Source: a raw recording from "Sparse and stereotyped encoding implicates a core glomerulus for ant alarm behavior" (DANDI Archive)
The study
The authors image odour-evoked calcium signals in the antennal lobe, the brain's first smell centre, of living clonal raider ants (Ooceraea biroi). Ants are given alarm pheromones, general odorants or paraffin oil (negative control), to ask how alarm pheromones are represented across glomeruli and how alike this is between individuals.

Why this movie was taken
It belongs to the unilateral alarm pheromone set. A worker 98-104 days into adulthood (ObirOrco-QF2, 15xQUAS-GCaMP6s, ie1-DsRed) receives 0.75% 4-methyl-3-heptanone from 2.3 to 7.3 s. GCaMP6s in olfactory sensory neuron axons brightens as calcium rises. Right antennal lobe; up is lateral, right is anterior, though the picture may be rotated or mirrored. Left panel: fluorescence, dim planes brightened. Right panel: largest dF/F among planes against the first two volumes, black (0% or less) to white (+162%); falls are not shown. Two-photon, 40 volumes about 1.2 s apart, 0-47.18 s; 0.385 µm per pixel. Each frame is a maximum projection of 8 of 33 planes (35-140 µm deep), so depth is lost. Sideways shifts were cancelled per plane; remaining movement or depth drift can cause speckle, patches or bright edges. Bleaching was not corrected.

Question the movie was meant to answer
Does fluorescence in the antennal lobe change around the odour period, and if so where, when and for how long?

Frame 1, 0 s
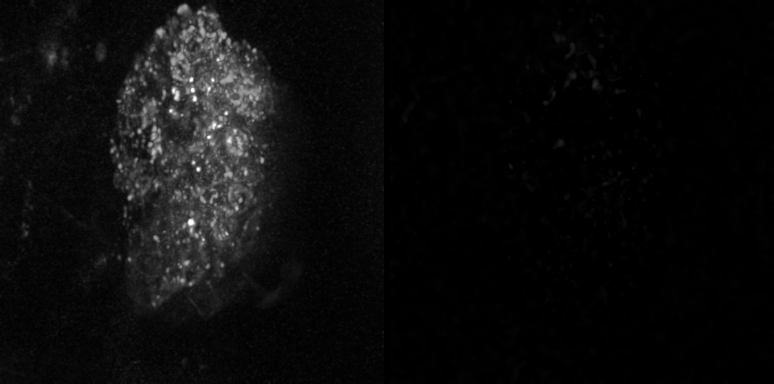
The olfactory sensory neurons of this ant's right antennal lobe are at rest, about two seconds before the odour arrives. Their cell bodies sit in the antenna, outside the view, and what glows here is their axons, filled with GCaMP6s through the Orco promoter. In insects generally, neurons with the same odorant receptor converge on one or a few glomeruli, where they synapse onto projection neurons and local interneurons that carry no label here. Clonal raider ants have roughly 500 glomeruli, so the lobe is densely packed, with rounded and ring-like axon tufts showing at rest. The brightest puncta are probably swollen terminals or indicator-rich clumps; brightness alone does not mean activity.

When an odorant opens receptor-Orco channels, the neurons depolarise and fire, and calcium enters their terminals through voltage-gated channels, brightening GCaMP6s. The experiment asks which glomeruli 4-methyl-3-heptanone, an alarm pheromone, recruits: a few, or many across the lobe.

The change map is almost empty, with faint flecks mainly toward the lateral end. This volume is part of its own baseline, so near-zero change is expected and cannot rule out steady spontaneous firing; the flecks fit noise or slight movement better than a glomerular response.

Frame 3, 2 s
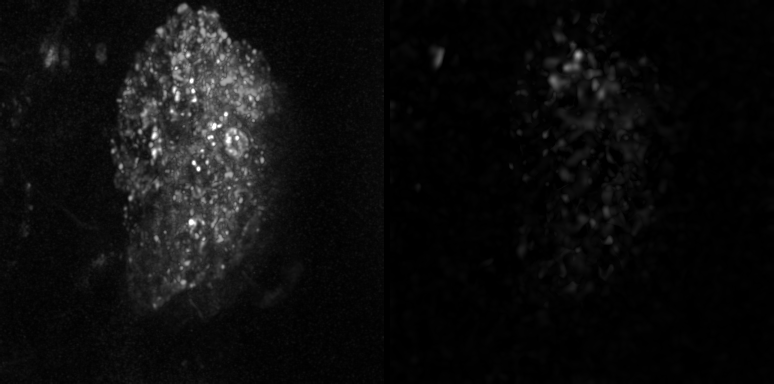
The sensory axons are now entering the odour period, and the lobe shows its first widespread change, though it is not yet a convincing odour response. This volume spans roughly 0.1 to 1.3 s after the nominal odour onset, so vapour may have reached the antenna before it ended, and fast calcium entry into the terminals could already show.

Small, weak rises are scattered through the lobe and are strongest toward the lateral end, where two compact patches stand out, about half to two-thirds above rest. They are only some 3-5 µm across, against about 10 µm for the ring-like tuft in the anterior half, so they may be terminals within a glomerulus. Fluorescence of the whole lobe also rises about 2%, against the slow loss expected from bleaching. Both fit early calcium entry. However, a structure outside the lobe brightens too and a ring-like lateral tuft loses definition, which suggest that the tissue shifted in depth. The anatomy had already changed between the two baseline volumes, so settling began before the odour, and the anterior ring hardly changes now. A real response should persist and strengthen in the same places while odour flows.

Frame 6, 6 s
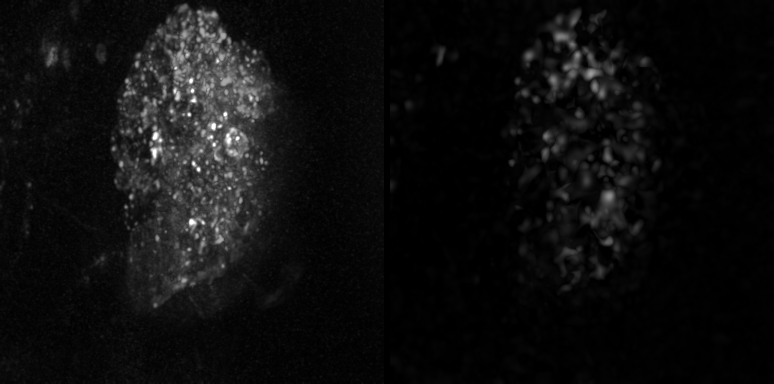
The tissue probably shifts again in the volume starting near 6 s, and a brief medial rise that looks like odour-driven input comes with it. A compact patch in the medial half goes from a faint rise to about 70% above rest within one volume. Sensory neurons sharing a receptor and firing together could load their terminals this fast. But patches at the lateral tip and on the anterior side of the lateral end roughly double in the same volume, and small, edged rises appear across nearly the whole lobe, while some tissue looks dimmer. Such widely separated, simultaneous steps favour a depth shift over recruitment of one glomerulus, though a weak distributed response could be mixed in.

The two lateral patches seen at 2 s behave differently. They persist in place at about 50-65% above rest through the first half of the odour period and do not join this step. That could be terminals holding raised calcium while odour flows, or a steady depth offset, which would look the same.

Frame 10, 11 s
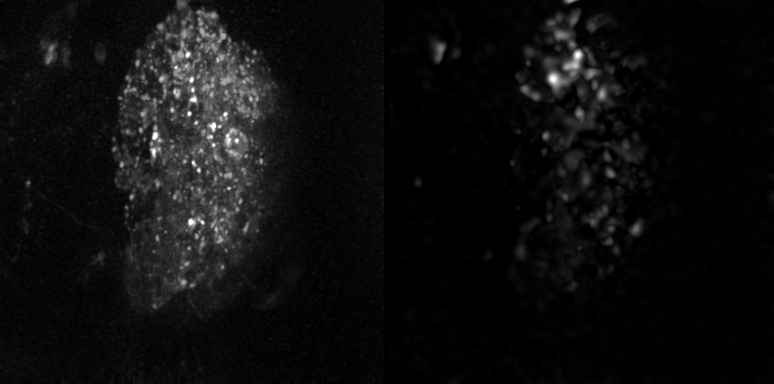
The two lateral regions that first rose at 2 s are now the main candidates for odour-driven input. After holding near 50-65% above rest through most of the odour, both step up to nearly 90% in the volume starting near 7.3 s, as the odour nominally ends, then climb without moving to about 120% at 11 s. If this is neural, calcium is still building in the sensory terminals there almost 4 s after valve closure. Slow GCaMP6s decay could prolong a signal but not explain a further rise, so lingering vapour or sustained firing would be needed. Each region is only about 5-6 µm across, so it may be a small glomerulus or a group of terminals within one.

Tissue drift remains a serious alternative, because a structure outside the lobe brightens over the same period and a sharp edge appears at the lateral tip by 11 s. The candidates' compact shape and persistence favour real activity, but not decisively.

The medial patch dims by 7 s, partly returns at 8 s and is nearly gone at 11 s, as a passing shift would produce. Most other rises stay weak, giving no clear evidence of lobe-wide recruitment.

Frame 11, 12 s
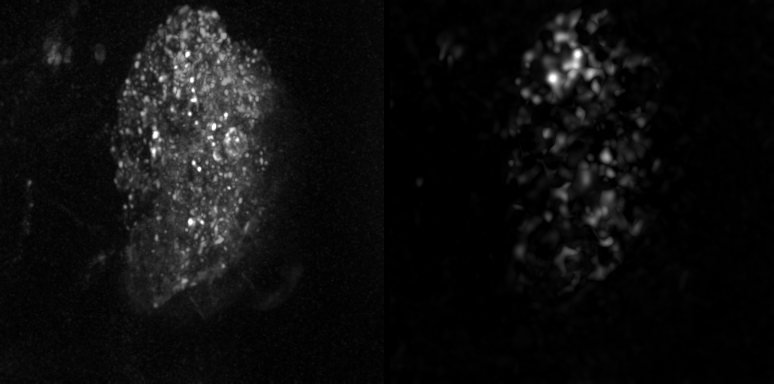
The two compact lateral regions keep their elevated signal, which strengthens the case that sensory terminals there still hold raised calcium nearly 5 s after the odour nominally ended. They stay in place, slightly stronger than at 11 s, while the rise in the structure outside the lobe largely fades. That separation makes one shared tissue shift a poorer explanation, although a local depth offset within the lobe could still hold them up.

If the signal is neural, calcium entry there is now roughly balanced by clearance, or slow GCaMP6s decay is covering the start of a decline; one interval cannot tell these apart.

Weak rises elsewhere rearrange. A neighbouring lateral patch fades while more small patches appear through the middle and medial lobe. Such scattered turnover fits renewed movement better than late recruitment of many glomeruli.

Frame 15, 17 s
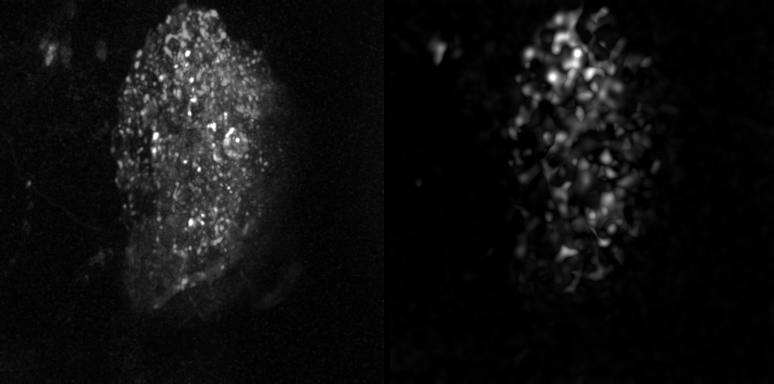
The two compact lateral regions pass their peak and begin to fade, as expected if calcium is now being cleared from the sensory terminals faster than it enters. Both brighten further at 13 s, to about 150% above rest and nearly 6 s after the nominal end of the odour, so the apparent plateau at 12 s was not yet the start of a decline. They then weaken through 15 and 16 s without moving, and remain clearly raised at 17 s. A fall over several seconds is compatible with slow GCaMP6s decay after firing drops.

Movement still complicates this. Puncta in the medial half flare with the lateral regions at 13 s and drop with them at 15 s, and the structure outside the lobe does the same, so part of the 13 s peak could be a shift in depth. At 16 s, though, the regions fade as that structure brightens, which argues against one shared cause. At 17 s, irregular, sharp-edged rises spread across the lobe while ring-like tufts at the lateral tip become clearer and medial tissue dims. That is probably another tissue shift rather than late recruitment of many glomeruli.

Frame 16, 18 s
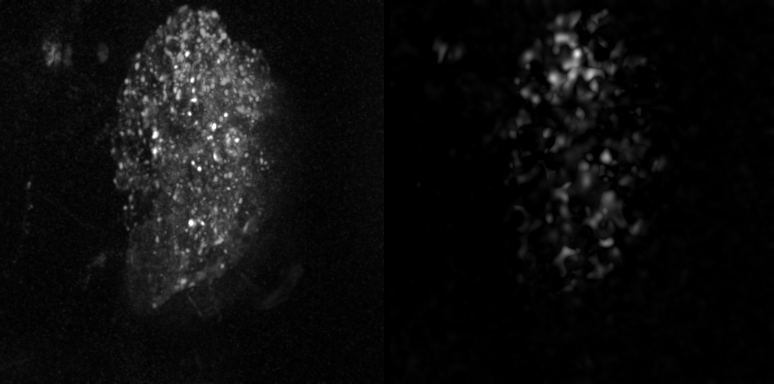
The rises that spread across the lobe at 17 s mostly subside within about one volume, which supports brief tissue movement over late recruitment of many glomeruli. Calcium clearance could produce a rapid fall in any one glomerulus. Here, though, weak patches fade together through the middle and medial lobe, the structure outside the lobe loses signal too, and a ring-like axon tuft in the anterior half becomes less distinct. Those shared changes fit the tissue moving to another depth.

The two lateral candidate regions also dim, but they hold their positions and remain among the strongest rises, more than 10 s after the odour nominally ended. The sensory terminals there may still be clearing calcium, with slow GCaMP6s decay prolonging the signal. Because the loss is shared, this drop cannot be read as their decay rate. Neighbouring lateral patches also persist, so a lasting local depth offset remains possible.

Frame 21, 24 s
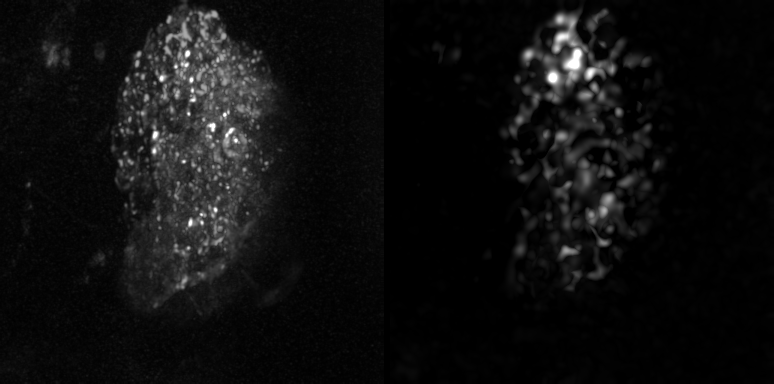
The two lateral candidate regions do not follow a simple calcium decay. They brighten at 19 s, ease through 23 s, then brighten abruptly at 24 s, nearly 17 s after the odour nominally ended. Slow GCaMP6s decay can prolong a signal but cannot raise it again, so my reading of the earlier fade as calcium clearance now looks weaker.

The 19 s rise is fairly local, with weak patches elsewhere not rising in step, so renewed firing in those terminals is possible, as is a local depth shift. The 24 s jump is different. Edged rises appear across the lobe at once, including a curved band through its middle, while ring-like tufts at the lateral tip sharpen and medial tissue dims. This repeats the 17 s pattern and most likely reflects the brain moving, perhaps with muscle or haemolymph movements, rather than many glomeruli being recruited. The lateral regions' persistence could still include a sensory response, but its size and duration cannot be read here.

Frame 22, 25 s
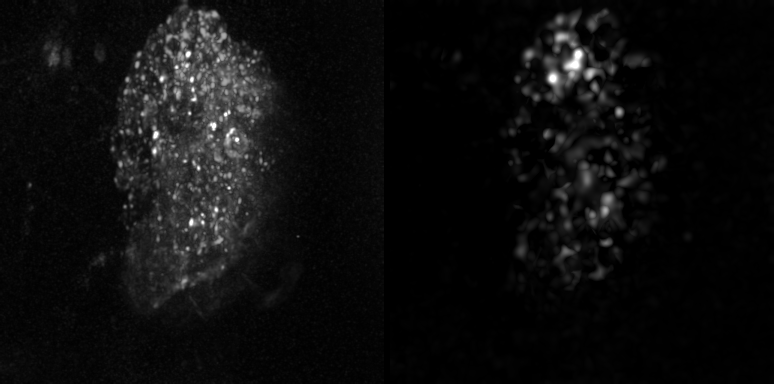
The brain appears to be settling back after the 24 s shift, much as it did at 18 s. Weak rises fade together through the middle of the lobe, including the curved band, and the structure outside the lobe dims too. Ring-like axon tufts at the lateral tip lose definition while the medial border and its fine fibres become clearer, reversing the 24 s change. Calcium clearance in separate glomeruli would not explain these anatomical changes.

The two lateral candidate regions lose much less and remain the strongest rises, nearly 18 s after the odour nominally ended. Their sensory terminals may therefore hold raised calcium that the brief shift only added to, but a lasting local depth offset would look the same. A small spot in the anterior half stays bright, perhaps slightly brighter, and a medial cluster persists while their surroundings fade. Neither is tied to the odour by its timing, so neither is good evidence of a new glomerular response.

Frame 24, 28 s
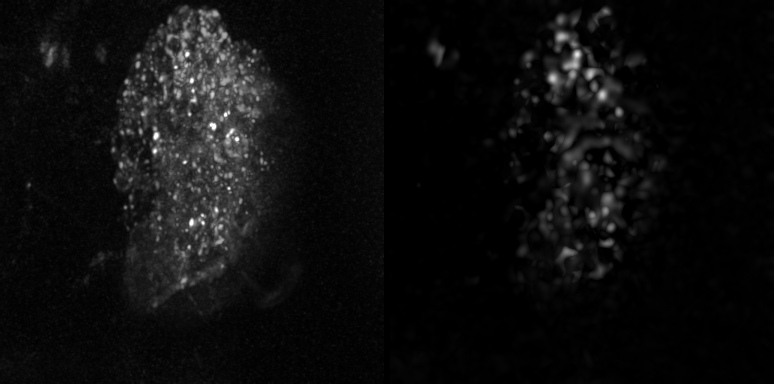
The two lateral candidate regions lose much of their raised signal by 28 s, about 20 s after the odour nominally ended. They fade stepwise through 27 s without moving, and remain raised but no longer stand far above their neighbours. Calcium clearance from sensory terminals and GCaMP6s decay could give a fall at this pace. However, it follows the movement-linked jump at 24 s, so it may equally be that offset being lost.

The tissue is also shifting again. The structure outside the lobe brightens progressively, the curved band through the middle strengthens, and the ring-like axon tuft in the anterior half becomes less distinct. A long arc crossing the lobe is unlike one glomerulus, and is probably a tissue boundary or tract exposed by a depth change.

A compact spot on the anterior, medial side of the candidates brightens again at 27 s and strengthens at 28 s. It flickered up in single volumes at 11, 13 and 17 s, dropping back between them, which suits puncta moving in and out of the imaged planes. Spontaneous firing in one glomerulus is possible, but its return during this shift, long after the odour, makes it weak evidence of a response.

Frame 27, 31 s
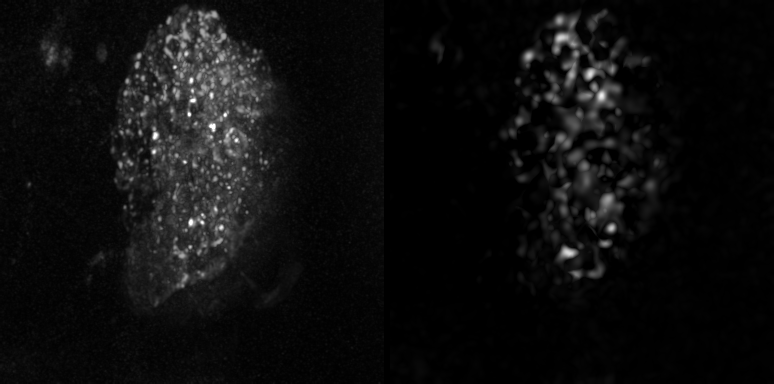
The two lateral candidate regions now lose their distinct identity, leaving no sustained glomerular signal to follow about 24 s after the odour nominally ended. Through 30 s their compact patches fade and break into hooked or elongated pieces. Calcium clearance from the sensory terminals would dim a glomerulus but should not reshape it, so a depth shift probably contributes.

The spot on their anterior, medial side dims at 30 s and recovers at 31 s, as does a small spot in the medial half. Separate glomeruli could fire spontaneously, but this shared dip and return fits movement better. At 31 s, edged rises again crowd the lobe while axon tufts at the lateral tip look clearer and the medial border dims, as at 17 and 24 s. This time the structure outside the lobe fades steadily and the curved band fragments, so the tissue is probably tilting or deforming, not moving as one block. That structure is therefore an imperfect guide to movement inside the lobe, and my earlier comparisons relied on it too heavily.

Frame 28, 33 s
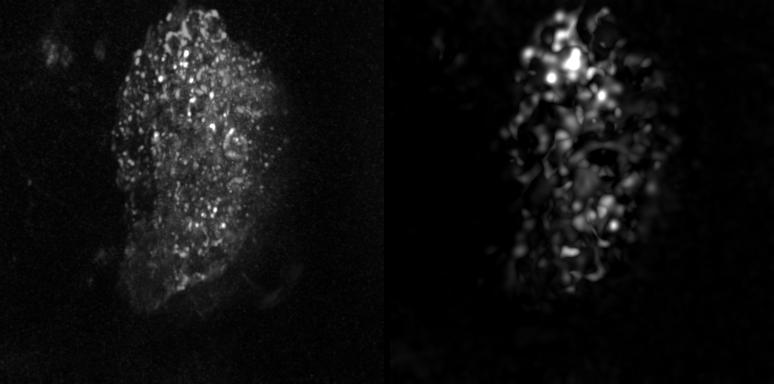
The brain probably makes one of its largest shifts so far, and two compact regions in the lateral part of the lobe brighten sharply with it, roughly 25 s after the odour nominally ended. They lie where the two earlier candidates sat, so my 31 s reading that those had lost their identity was premature. The larger region replaces an elongated fragment, and both approach or reach the top of the change scale, near +162%.

A burst of firing in sensory neurons sharing a receptor could load their terminals with calcium this fast. But the jump is not confined to them: the average rise across the lobe grows by half, a patch at the posterior lateral edge and the spot anterior and medial to the candidates jump too, and the resting anatomy changes more than at any earlier step. The ring-like axon tufts at the lateral tip sharpen, the arc through the middle re-forms and the medial border blurs. Indicator-rich puncta moving into the imaged planes could produce the lateral rise as part of that shift. Activity added to a depth shift is possible, but lingering vapour is an unlikely driver this late, and the timing does not support an odour response.

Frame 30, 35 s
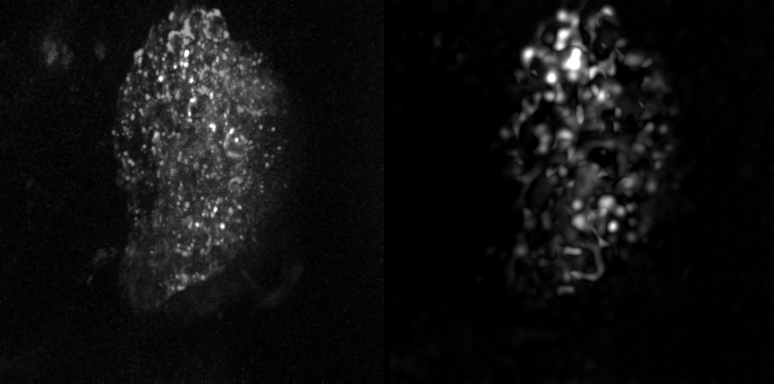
The two lateral regions keep their raised signal through 35 s without moving, so the 33 s jump was not a passing burst in their sensory terminals. GCaMP6s would probably have begun to decay after one short burst, so a plateau needs continued firing or a lasting depth offset. The larger region sits at the top of the change scale, which could hide a modest rise or fall.

The spot on their anterior, medial side holds at 34 s, then dims by about a fifth at 35 s but stays well raised. Calcium clearance there is possible, but the tissue deforms in the same volume: the arc through the middle weakens, the ring-like anterior tuft becomes clearer, and a thin, hooked band strengthens at the medial end. That band probably follows an edge or fibre bundle rather than a glomerulus. In the medial cluster, one patch brightens at 34 s and persists; spontaneous activity or movement could explain it. Nearly 28 s after the odour nominally ended, none of this is convincingly odour-driven.

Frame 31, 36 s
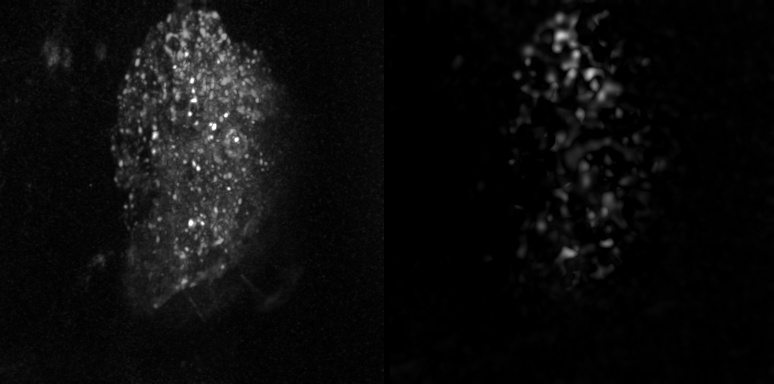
The brain probably shifts back toward its baseline depth within about one volume, and most of the apparent calcium signal disappears with it. The larger lateral region drops from the top of the change scale and breaks into small, dim pieces, its compact neighbours weaken, and the medial cluster and hooked medial band largely fade. Calcium clearance could dim individual glomeruli, but it would not make so many fall together or change the anatomy: the ring-like anterior tuft becomes clearer, tufts at the lateral tip are redrawn, and fine fibres reappear at the medial border.

This makes a depth offset the better explanation for most of the 33-35 s plateau, over continued firing of the sensory neurons. It also weakens the earlier case for odour-driven input at about the same place, since tissue displacement alone can probably produce compact, persistent rises there. Moderate patches anterior and medial to the former candidates remain, and the central arc persists faintly, so the tissue has not fully returned to baseline.

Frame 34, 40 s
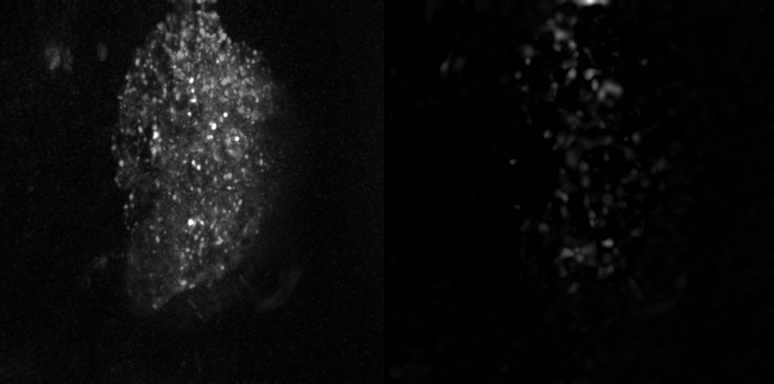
The brain stays almost settled through 39 s, then probably shifts again within one volume, taking much of the remaining apparent calcium signal with it. Until then the patches near the former lateral candidates hold their shape and strength, while the central arc only strengthens briefly at 38 s. By 40 s, more than 32 s after the odour nominally ended, rises fall together across the lobe. Ring-like axon tufts at the lateral tip and in the anterior half lose definition, and labelled tissue now reaches the lateral edge of the field. Calcium clearance from sensory terminals would not cause those anatomical changes.

A strong, band-like rise at that edge is probably tissue entering or an edge effect of motion correction, not a glomerulus firing.

A broad patch anterior and medial to the former candidates outlasts most neighbours. Sustained spontaneous firing is possible, but a local depth offset could also keep it raised, and its timing gives no link to the odour.

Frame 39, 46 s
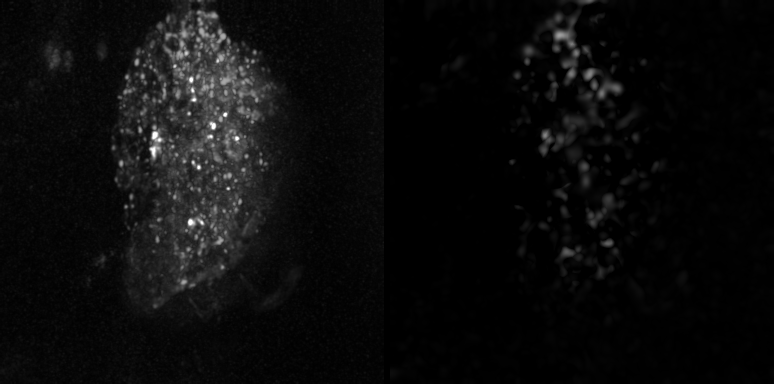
The brain probably keeps shifting and deforming to the end of the recording, with no clear odour response emerging. At the former lateral candidates, weak rises flicker from volume to volume, up at 42 s, down at 44 s, up at 45 s and down at 46 s, in step with a punctum far away in the medial cluster. Terminals of separate glomeruli are unlikely to alternate together, so small depth changes fit better. The central arc and nearby patches also brighten at 45 s, and the arc mostly fades by 46 s. Ring-like tufts at the lateral tip become clearer, while the band at the lateral edge fades through 45 s and partly returns at 46 s, supporting displaced tissue or an edge effect there.

A small cluster at the posterior side of the mid-lobe brightens abruptly at 45 s and remains raised as the arc fades. Local spontaneous firing could load calcium into those terminals. But the same place was similarly raised from 6 s into the twenties, and lost its rise with the 36 s shift, so indicator-rich puncta returning to the imaged planes are at least as likely. About 38 s after odour offset, this is not evidence of an odour response.

The broad patch anterior and medial to the former candidates also persists, more like a lasting offset than a transient. Some early input from 4-methyl-3-heptanone remains possible, but its location and duration cannot be established here.

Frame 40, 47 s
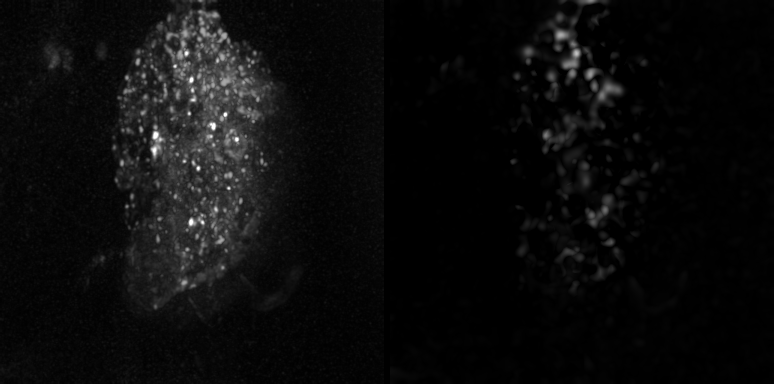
The brain ends the recording still slightly displaced, and its sensory axons show no new response that can be tied to 4-methyl-3-heptanone. Over this last volume, almost 40 s after the odour nominally ended, most rises keep their place and strength. The posterior mid-lobe cluster separates: one punctum stays raised while its medial neighbours dim. Calcium clearance in some terminals could do this, but the central arc also partly re-forms, joining the broad anterior patch through a curved limb, so a small further deformation is at least as likely.

The broad patch strengthens slightly instead of decaying, and one of the former lateral candidates brightens again, continuing its volume-to-volume flicker. Neither behaves like a signal fading after the odour, and depth changes explain them better.

Across the movie, fluorescence does change, but mostly in steps shared with tissue movement, over a slow loss of about 14% across the lobe that bleaching probably drives. The lateral rise, starting in the first odour volume at 2 s and stepping up from 7 to 13 s, remains the best-timed candidate for odour input, unconfirmed because similar rises recurred there long afterwards. A weak or brief response cannot be excluded.

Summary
Olfactory sensory neurons of this ant send axons from the antenna to the antennal lobe, where, in insects generally, those sharing a receptor converge on one or a few glomeruli. Odour-driven firing should raise calcium in their terminals and brighten GCaMP6s there. At 0 s the axons showed a granular, ring-marked resting pattern and almost no change. In the first odour volume, at 2 s, the whole lobe brightened by about 2% and two compact lateral regions rose to about half to two-thirds above rest. They held through most of the odour, stepped up as it ended at 7 s, and peaked near 150% at 13 s before easing; a medial patch flared only at 6 s. The lateral regions brightened again at 19 and 24 s, faded by 31 s, returned in the same place at 33-35 s and collapsed at 36 s. Around 17, 24, 31, 33, 36 and 40 s, rises changed across the lobe, mostly together with the resting anatomy, so the brain was probably shifting and deforming. The recording ended at 47 s with scattered, flickering rises, no clear decay back to baseline, and the lobe about 14% dimmer, probably mainly from bleaching.

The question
The movie answers this only partly. Fluorescence does change during and after the odour period, but no change can be firmly assigned to 4-methyl-3-heptanone. The best-timed candidate is the pair of lateral regions, up from 2 s, clear at 12 s and peaking near 13 s. They are still bright at 25 s and bright again at 35 s, without another programmed odour pulse, and the 36 s collapse accompanies a tissue shift. Other recordings of the same ant weaken the case. In a second 0.75% trial, nearly the same places rise at 2 s and ease, then climb higher from about 20 s with no odour; at 12%, the lateral rise is no larger. The small lobe-wide brightening at 2 s recurs in both trials, so it may be a weak, brief response. But the anatomy also changes then, and settling is already under way, in a similar pattern, between the two baseline volumes. No paraffin oil trial was available to separate these. I see no convincing lobe-wide recruitment. A weak, brief or sparse response cannot be excluded.

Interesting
1. Compact rises recur in the same lateral place (12, 25 and 35 s). They could be spontaneously active glomeruli, or indicator-rich terminals at a steep depth gradient; at about 5-8 µm through most of the movie they are smaller than the 10 µm ring-like tuft nearby. After 17 s, most of their variation follows pattern changes elsewhere in the lobe, so I favour displacement for much of that signal, with moderate confidence; the early rise is less clear. Single-plane traces, a calcium-insensitive axon label and repeated odour and paraffin oil trials would separate these.

2. The brain appears to move in abrupt, partly reversible steps. Muscle contraction or haemolymph flow could drive them, and alarm pheromone, which sets freely moving workers into an unsettled panic response [PMC9941220], might increase such movement. Confidence is moderate for movement and low for its cause. Filming antennae and muscles during imaging, and comparing step rates before and after odour and oil, would test this.

3. The sensory axons carry many very bright puncta at rest. They could be large terminals, or indicator accumulating in old axons of this roughly 100-day-old worker. Confidence is low. Synaptic markers or electron microscopy, and comparison with young workers, would tell. The puncta matter because small displacements of them can imitate calcium rises.

